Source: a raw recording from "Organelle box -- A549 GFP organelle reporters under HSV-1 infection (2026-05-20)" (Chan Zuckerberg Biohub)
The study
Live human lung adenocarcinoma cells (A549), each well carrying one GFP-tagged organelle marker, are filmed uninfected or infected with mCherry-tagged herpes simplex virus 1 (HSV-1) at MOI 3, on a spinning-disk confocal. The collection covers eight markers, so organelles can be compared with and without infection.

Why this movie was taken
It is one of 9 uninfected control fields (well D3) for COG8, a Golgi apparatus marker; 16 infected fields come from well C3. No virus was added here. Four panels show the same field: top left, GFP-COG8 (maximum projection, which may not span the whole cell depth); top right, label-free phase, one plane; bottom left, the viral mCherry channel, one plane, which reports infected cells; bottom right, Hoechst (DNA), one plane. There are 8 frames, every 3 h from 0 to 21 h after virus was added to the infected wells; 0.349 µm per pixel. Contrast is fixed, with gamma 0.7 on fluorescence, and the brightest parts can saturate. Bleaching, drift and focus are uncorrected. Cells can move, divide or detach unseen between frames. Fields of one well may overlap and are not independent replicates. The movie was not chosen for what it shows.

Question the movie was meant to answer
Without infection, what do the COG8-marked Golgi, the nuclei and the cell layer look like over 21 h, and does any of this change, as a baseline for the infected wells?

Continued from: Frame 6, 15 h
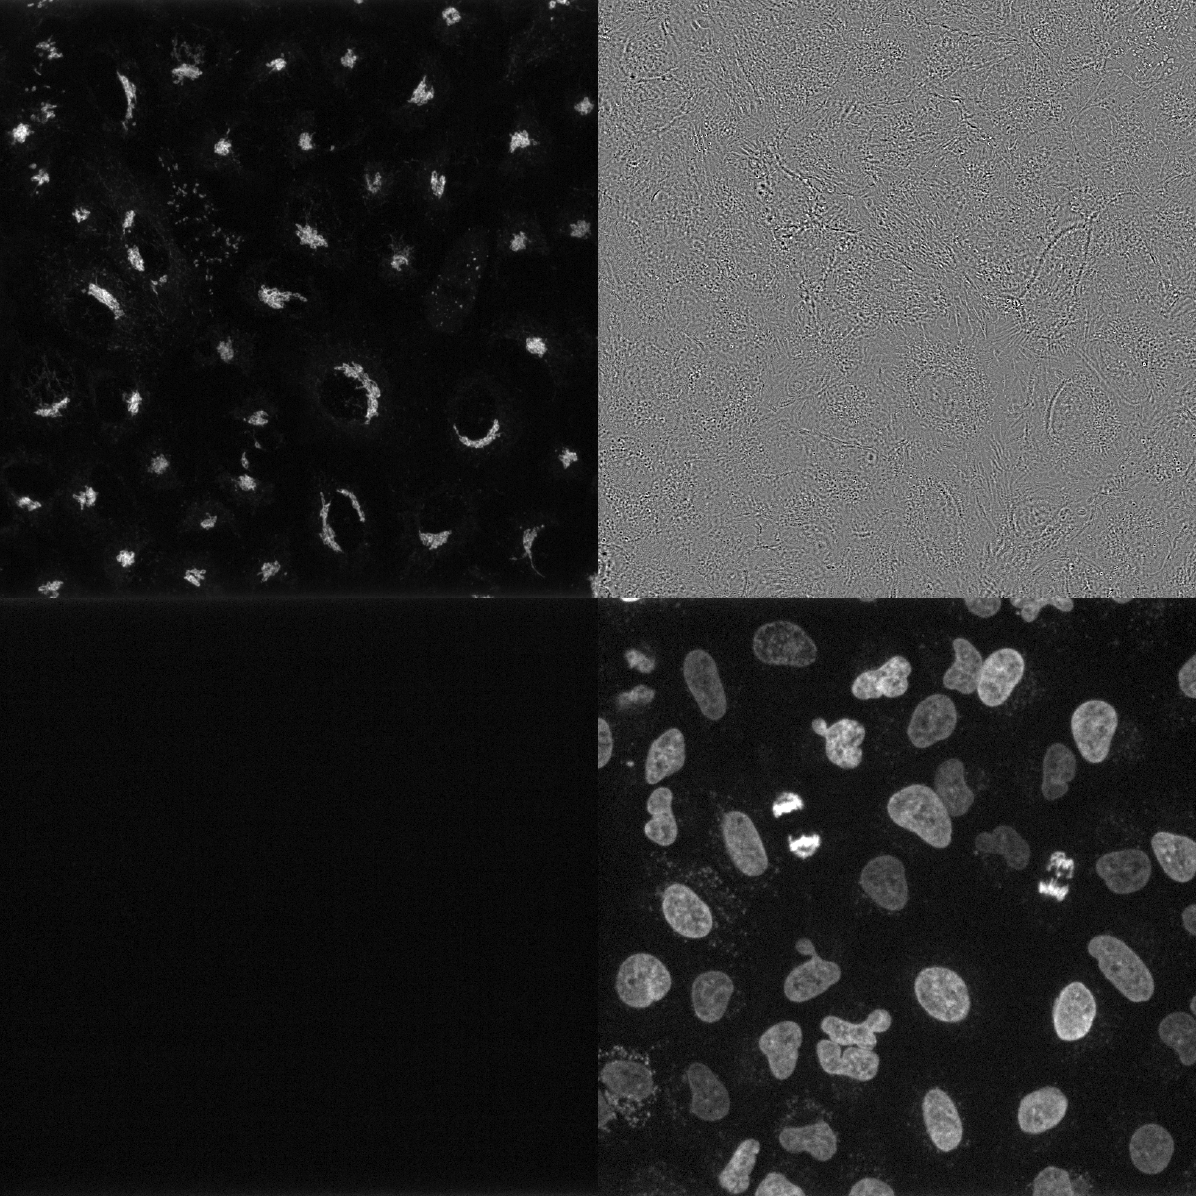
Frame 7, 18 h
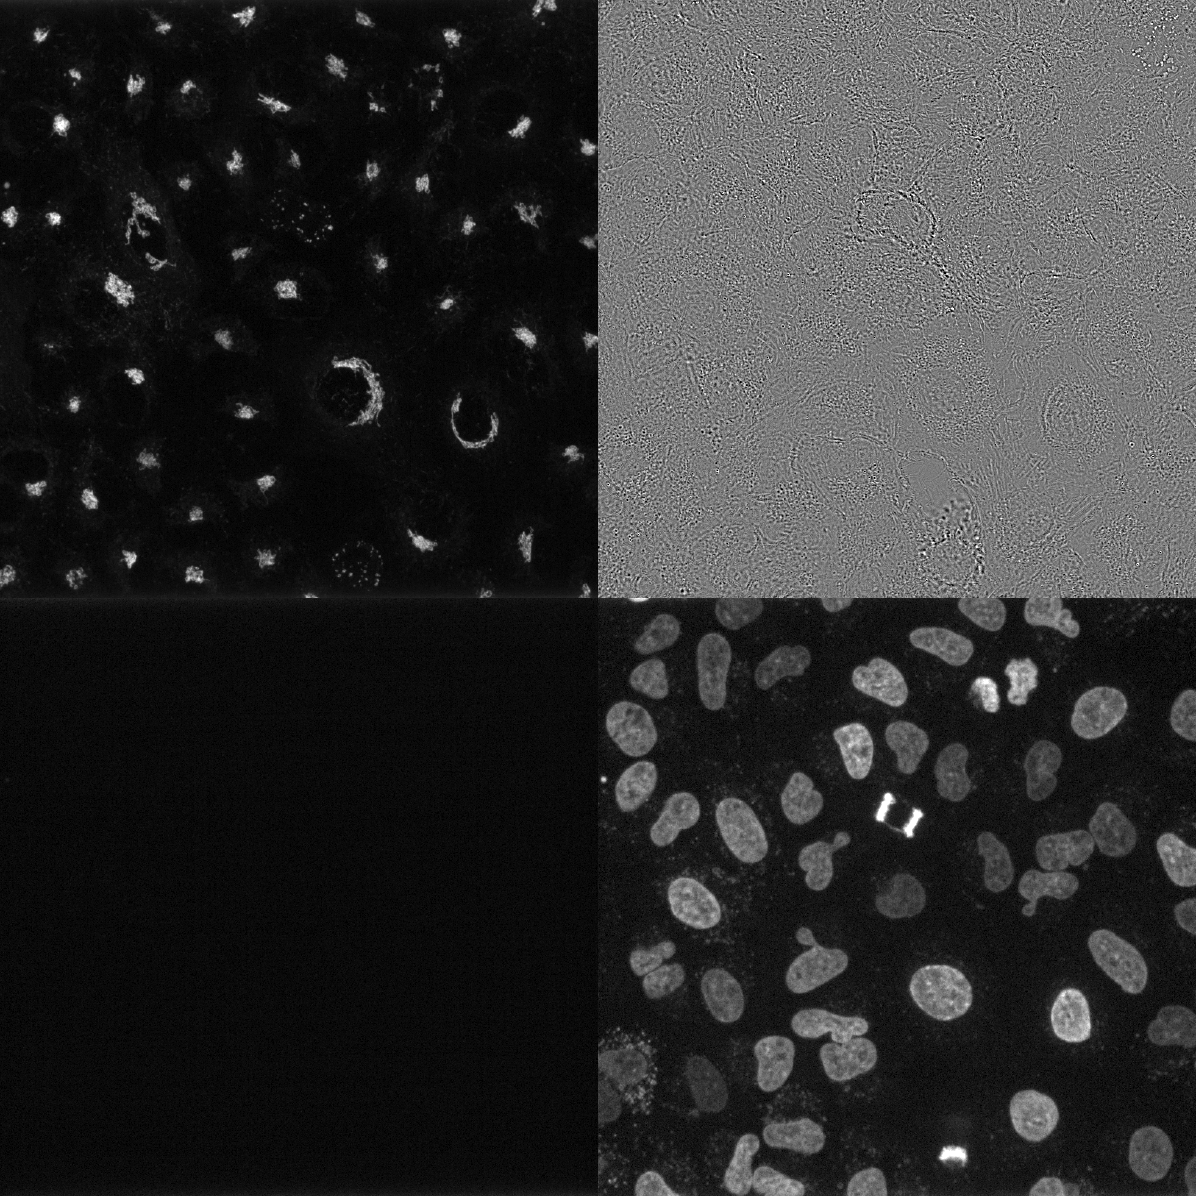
Division continues, and chromosome-segregation faults now appear to shape daughter nuclei. The 15 h cell with trailing anaphase chromatin has left two lobed nuclei, one with a stalked bud; a daughter of the telophase pair is also budded. This strengthens the suspected link between incomplete chromatin separation and budding. A new mid-layer anaphase has two thin chromatin strands still joining its plates, probably bridges.

That cell's compact COG8 patch has become scattered puncta, and a metaphase cell near the lower edge has likewise replaced two long arcs with puncta. So Golgi dispersal ranges from dots to haze here, without tracking stage neatly. The metaphase cell has also rounded, and beside it a bare or very thin patch of about 100 µm² has appeared in the closed layer, probably where its edge retracted. Elsewhere, a late-telophase pair is already gathering COG8 fragments, while the 15 h mitotic cells' daughters have compact patches. At the left, two small nuclei replace one whose Golgi was meshed, suggesting an unseen division.

Interphase ribbons still remodel: one arc has nearly closed into a ring, and pieces flanking another nucleus have opened into a mesh over it. The viral channel remains essentially empty.

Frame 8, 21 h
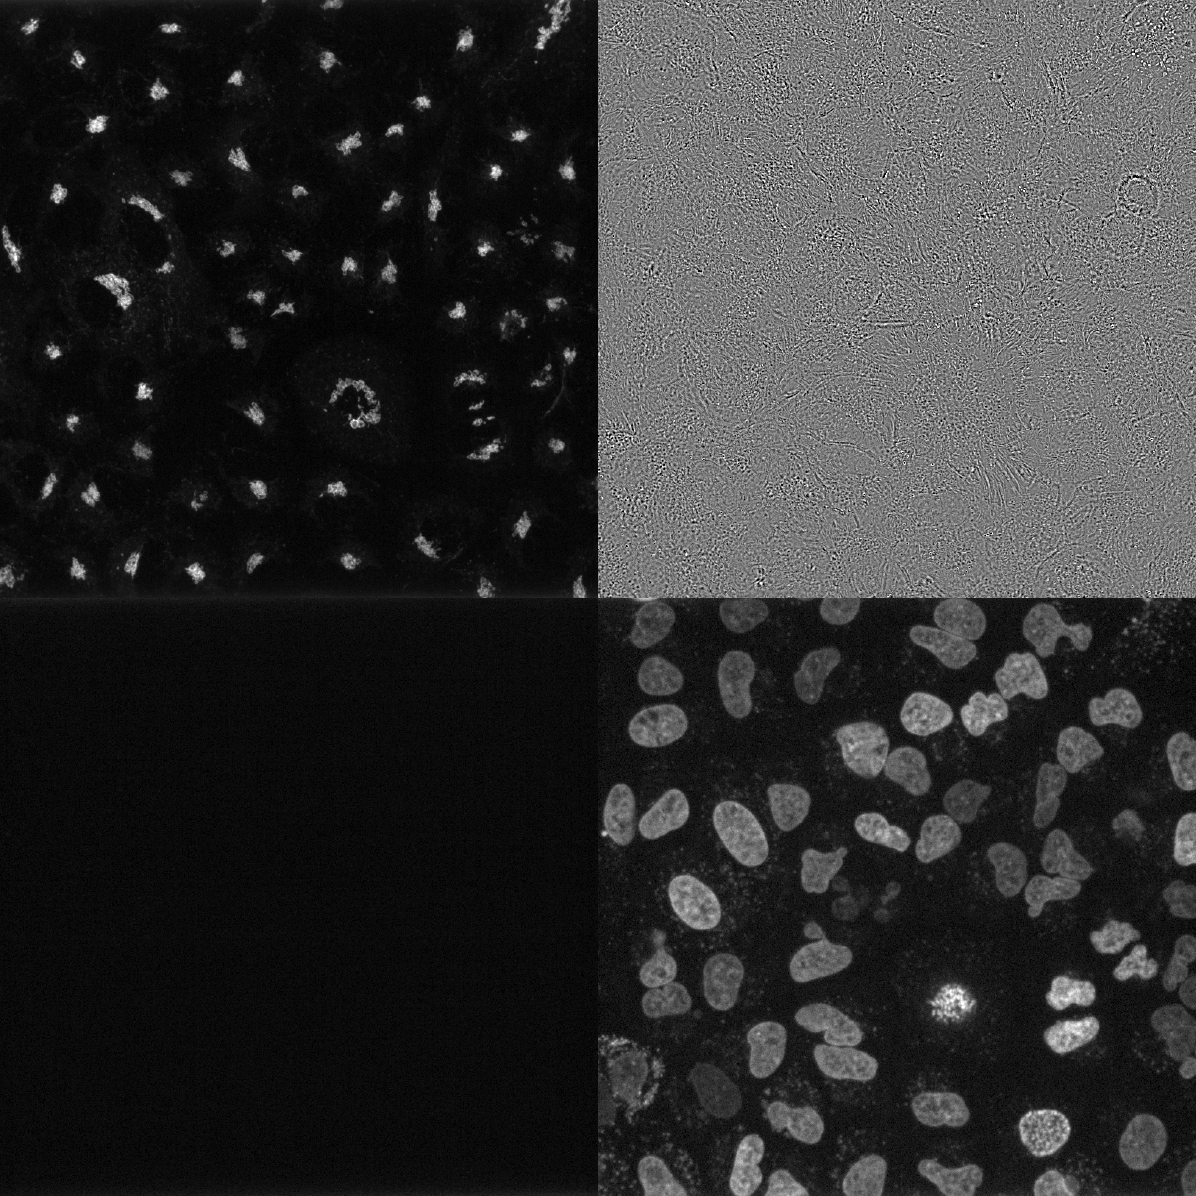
Division continues in the uninfected layer, which has covered the small patch beside the 18 h metaphase cell, and the Golgi opens in step with it. The cell whose 18 h arc curved around a large round nucleus now has prometaphase-like chromosomes encircled by chunky COG8 fragments, probably a ribbon breaking up but not yet dispersed. A nearby granular nucleus, possibly in prophase, keeps a compact Golgi. The ringed cell has become two bright nuclei with COG8 beyond each and pieces between them; in other cells, Golgi reforms on both polar and midbody sides before merging [PMC4679863]. A neighbour's elongated nucleus is likewise replaced by two lobed ones.

The 18 h metaphase and bridged-anaphase cells have probably finished, since small nuclei and compact COG8 patches lie near both sites; one nucleus at the latter is constricted. In mid-layer, a dim nucleus has become several globules near two compact patches, which favours a faulty mitosis, though apoptosis is possible.

Most interphase Golgi stay compact and the viral channel stays empty, so scattered COG8 or misshapen nuclei alone cannot identify infection.

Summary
COG8 marks the Golgi, where the COG complex tethers vesicles recycling glycosylation enzymes. These A549 cells usually keep it compact beside the nucleus, remodel it in interphase and take it apart to divide. At 0 h a bare gap of about 1,850 µm² broke the layer; neighbouring cells had covered about four fifths of it by 6 h and closed it by 9 h. Division continued, and the count rises from about 42 to about 65 nuclei, some possibly brought in by migration or drift. One small opening (about 100 µm²) beside a rounded metaphase cell at 18 h was gone by 21 h.

Mitotic cells showed COG8 as puncta, streaks or haze (12–18 h), or as chunky fragments around prometaphase-like chromosomes (21 h). Small nuclei with compact patches later lay near most division sites, so dispersal is reversible, although 3 h sampling makes daughter identity probable rather than certain. Between divisions, Golgi opened into meshes, arcs and rings, or compacted again (3–21 h). Some nuclei were lobed or budded throughout. By 21 h the layer was crowded with smaller nuclei and mostly compact Golgi.

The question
The movie answers it clearly for this field, partly as a general baseline. Uninfected Golgi are mainly compact and juxtanuclear throughout; those spanning at least half the nuclear circumference peak at 12 h, at only 5 of 34 measured nuclei. Mitosis disperses the Golgi (0, 12, 15, 18, 21 h), and apparent daughters rebuild it within about 3 h. Nuclei become more numerous and, after 12 h, smaller (median about 218 to 181 µm²). COG8 signal within Golgi fades by about a quarter and nuclear Hoechst by about 40%, so dimming alone is not infection; bleaching is a likely cause. The viral channel holds only a debris-like speck. Two other uninfected fields of this well likewise close their gaps (by 6 h), gain nuclei and fade. In two infected fields, mCherry rises from 6 h, Golgi become scattered puncta by 9 h and stay so at 15 h, including in cells with little mCherry, and gaps persist. Sustained interphase dispersal is therefore the difference to score. One uninfected well cannot show variation between wells.

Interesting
1. *Encircling Golgi often preceded division.* Of seven cells whose COG8 spanned at least half the nuclear circumference at 12–18 h, six were mitotic or apparently divided by 21 h, and a prophase-like nucleus at 0 h was similar. Ribbon unlinking in G2 is known [PMC4679863], but larger cells could also spread their Golgi. Confidence is moderate: one cell kept an arc for at least 12 h before mitosis, probably longer than G2, one mesh compacted again, and compact-Golgi cells also divided. Test with a FUCCI cell-cycle reporter and 10-minute imaging.

2. *Chromatin segregation faults seemed to leave misshapen nuclei.* Trailing or bridging anaphases (15, 18 h) preceded lobed or constricted nuclei, and one stalked bud persisted from 9 to 21 h. In HeLa cells, buds form from chromatin bridges but also in interphase [PMC2851613]. Confidence is moderate. Buds at 0 h predate filming, but Hoechst illumination could add damage. Test with rapid H2B imaging without Hoechst, plus lamin and cGAS staining.

3. *Hoechst-positive puncta accumulate outside nuclei.* They begin most densely at one field edge and rise about threefold by 21 h across the layer. Two other uninfected fields show a similar rise; two infected ones do not. They could be mitochondrial nucleoids, dye in lysosomes, debris or mycoplasma. The rise is clear; their identity is not. Test with mitochondrial and lysosomal markers and mycoplasma PCR.

